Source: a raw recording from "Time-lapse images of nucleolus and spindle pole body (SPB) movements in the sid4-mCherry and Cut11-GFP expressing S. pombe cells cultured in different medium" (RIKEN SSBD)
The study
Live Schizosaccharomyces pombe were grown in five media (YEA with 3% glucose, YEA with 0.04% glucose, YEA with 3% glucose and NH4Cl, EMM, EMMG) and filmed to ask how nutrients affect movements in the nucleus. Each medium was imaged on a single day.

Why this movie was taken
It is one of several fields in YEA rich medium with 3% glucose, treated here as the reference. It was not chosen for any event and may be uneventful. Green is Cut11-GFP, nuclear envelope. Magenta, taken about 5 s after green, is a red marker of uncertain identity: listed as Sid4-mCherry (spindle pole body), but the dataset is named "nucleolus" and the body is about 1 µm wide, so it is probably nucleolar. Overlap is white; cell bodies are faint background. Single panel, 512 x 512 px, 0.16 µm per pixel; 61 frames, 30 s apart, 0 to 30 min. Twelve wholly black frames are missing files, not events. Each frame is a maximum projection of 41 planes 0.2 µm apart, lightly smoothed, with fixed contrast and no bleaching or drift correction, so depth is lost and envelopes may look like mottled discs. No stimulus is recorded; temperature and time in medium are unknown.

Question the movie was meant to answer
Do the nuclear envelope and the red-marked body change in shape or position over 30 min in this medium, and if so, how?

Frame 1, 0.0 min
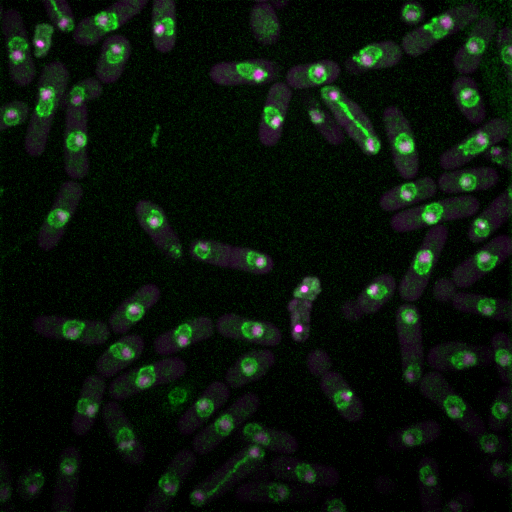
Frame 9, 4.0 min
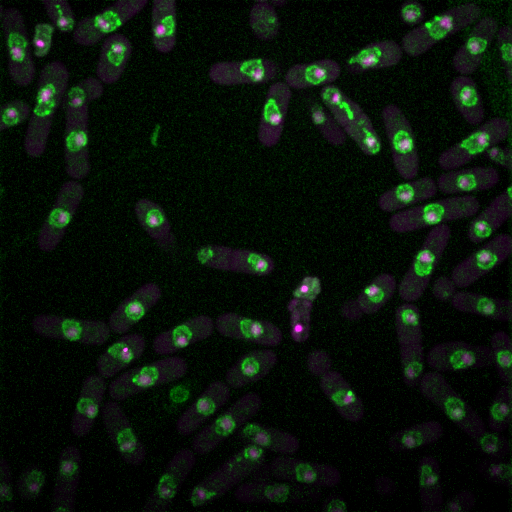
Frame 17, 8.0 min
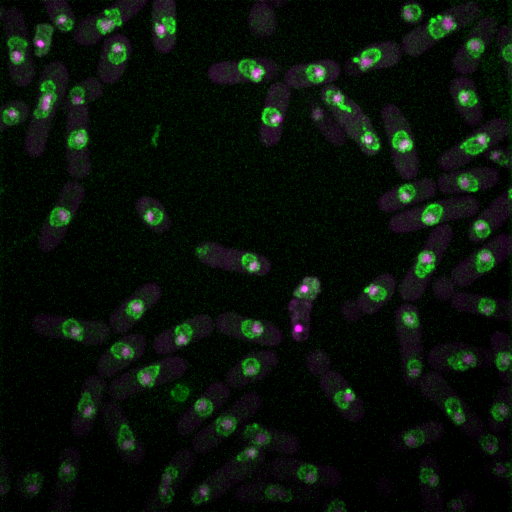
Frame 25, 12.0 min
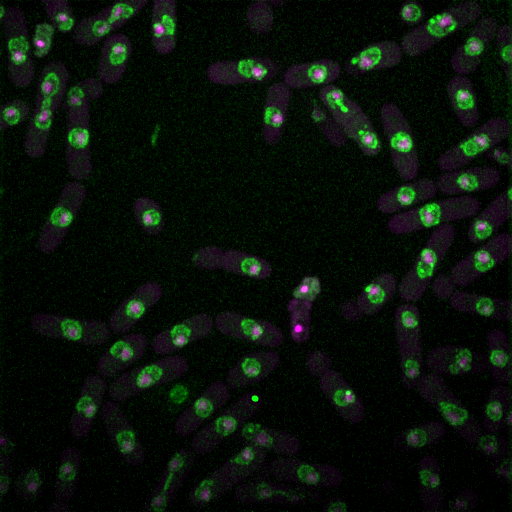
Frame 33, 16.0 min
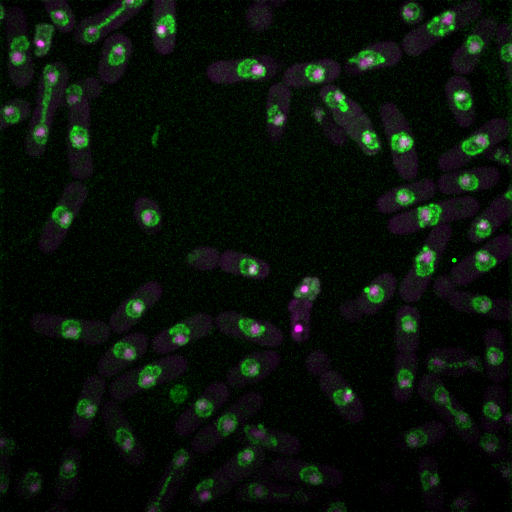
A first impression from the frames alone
An unusually Cut11-rich bridge collapses into a one-sided remnant that persists over 20 min. Seen: at 0 min this bridge is thicker and brighter than the later thin bridges. It breaks into unequal pieces. The longer piece shortens into a compact bright clump that abuts one daughter from about 8 min and is still bright at 27 min, while the other daughter has lost nearly all its beads by about 16 min. Remnants at the upper-left bridge cleared within minutes. Inference: surplus pore protein or membrane in the bridge may exceed what the daughter envelope can absorb, or the clump may be a sealed membrane whorl, autophagy cargo or defective pores. If it stays nuclear, the sisters inherit unequal pore material.

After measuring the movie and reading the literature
Bright nuclear-bridge leftover sticks to one daughter nucleus
In one dividing fission yeast cell, a bright strand of nuclear envelope between the two new nuclei broke unevenly, and its larger piece shrank to a bright rod that stayed beside one nucleus for about 25 minutes, the longest of six bridges that could be followed.

Tests first. Whether the remnant is continuous with the envelope, exchanges with it, or holds real pores cannot be tested with one marker in projection. The two consequences that could be tested did not come out: bridge brightness does not reliably predict remnant lifetime (rho 0.70, p 0.12, six bridges; 0.46 without this cell), and the sisters do not receive detectably unequal Cut11.

What is seen. At the end of closed mitosis a fission yeast nucleus is two lobes joined by a thin tube, which breaks. In this cell the tube is the brightest per length measured in the field, 17.7 against 3-12 units/um, although relative to its own bright envelope it is ordinary. It opens at 1.5-2 min. The thinner piece is absorbed by the lower nucleus, with a last bead at 12.5 min. The thicker piece shortens into a rod beside the upper nucleus and barely changes from 7 to 21.5 min (77 to 69 units). At 22-22.5 min the sisters hinge apart and the upper nucleus leaves the imaged depth. The rod turns with it, is still bright at 27 min and vanishes with it, so its end is not clearance.

How common. Of six bridges followed for at least 10 min after breakage, three kept a remnant for 10 min or more, in three fields, and only this one beyond 15 min. Bright patches on ordinary nuclei can also last. This cell is the extreme of a range.

Inheritance. Totals on the two sides are within about 13%. The rod-bearing nucleus is dimmer on the half away from the bridge, 0.73 of its sister, but ten other pairs span 0.68-1.91, so I withdraw the idea that its envelope is depleted.

Could the data handling produce it? A maximum projection can make a neighbouring object look attached and hides depth, so contact is not shown. Clipping of 33-46 pixels can hide slow decay and makes all amounts minimum values. Black frames and 30 s sampling do not matter for a rod present in every usable frame. Contrast is set per movie, so absolute brightness between fields is not comparable.

Explanation. Incomplete reabsorption of surplus bridge envelope is likeliest (about 55%); a sealed whorl beside the nucleus is next. Both are inferences. The nearest work opened, PMC8967992, already reports Cut11 in bridges, excess material sent there in nem1 mutants, and unequal sister pore density. What remains is a long-lived remnant in one cell. The record does not mention it, and key bridge papers were not opened.

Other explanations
1. Sealed membrane whorl or vesicle beside the nucleus, no longer continuous (about 25%). For: near-constant signal. Against: it turns with the nucleus and its inner end overlaps the envelope in projection, though overlap does not show contact. 2. An ordinary bright envelope patch (about 10%). For: bright patches on other nuclei give tracks of up to 30 min, and a lobe recurs on the lower sister. Against: the rod descends visibly from the bridge and its hot fraction is near the 99th percentile. 3. Autophagy cargo or defective pores (about 5%): no marker; no loss or vacuole delivery seen. 4. Projection, focus or clipping artefact (about 5%): the rod is in every non-black frame to 27 min; see full report.

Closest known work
Nearest: PMC8967992 (opened, passages only). It reports bridge midzone pores containing Cut11 and Nup37 but lacking Nup60, excess membrane and pore clusters sent to the bridge in nem1 mutants with normal daughters afterwards, and 8 of 20 sister pairs differing by 20% or more in pore density. Same: Cut11-rich bridge material, and sister differences. Differs: here bridge material stays beside one daughter for about 25 min, in a strain not described as a mutant. Left as possibly new: only the duration and stability of that remnant, in one cell. PMC11148042 (opened, passages): midregion envelope breakdown after pore dismantling, delayed in taz1 mutants in the cold; no long-lived remnant in the passages read. PMC13169360 (opened): Alx1 at the S. pombe SPB hole, not on a mitotic 'tail'. PMC7619396 (opened, passages): envelope flares in nem1/spo7 mutants. PMC4728079 and PMC7529410: abstracts only. Dey 2020, Exposito-Serrano 2020 and Lucena 2015 were not opened; known only as cited in PMC8967992, and they could show such remnants.

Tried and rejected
My earlier idea that the rod leaves its daughter's envelope poorer in Cut11 (0.45-0.7 of the sister outside the rod, mask-dependent): withdrawn, because the bridge-free half gives 0.73-0.85 and ten other pairs span wider. Kymograph: too wide to separate rod from envelope. Bright-object tracking: ordinary nuclei also give long tracks, so no test of uniqueness. Nuclear totals in a check are unreliable near edges; bridge routes for B, L and the EMM cell are partly misplaced, so B's brightness in the correlation is approximate. The hot-fraction misses the field 9 remnant present at frame 1 (0.00-0.10 although visible) because its envelope is bright, so lifetimes are underestimated in bright nuclei. Sister totals in a check step at frame 23 where the background estimate changes; only ratios are used. C (4.5 of 5 min) and E (0.5 of 5 min) were censored and not counted in the six. First crop in a check was misplaced.

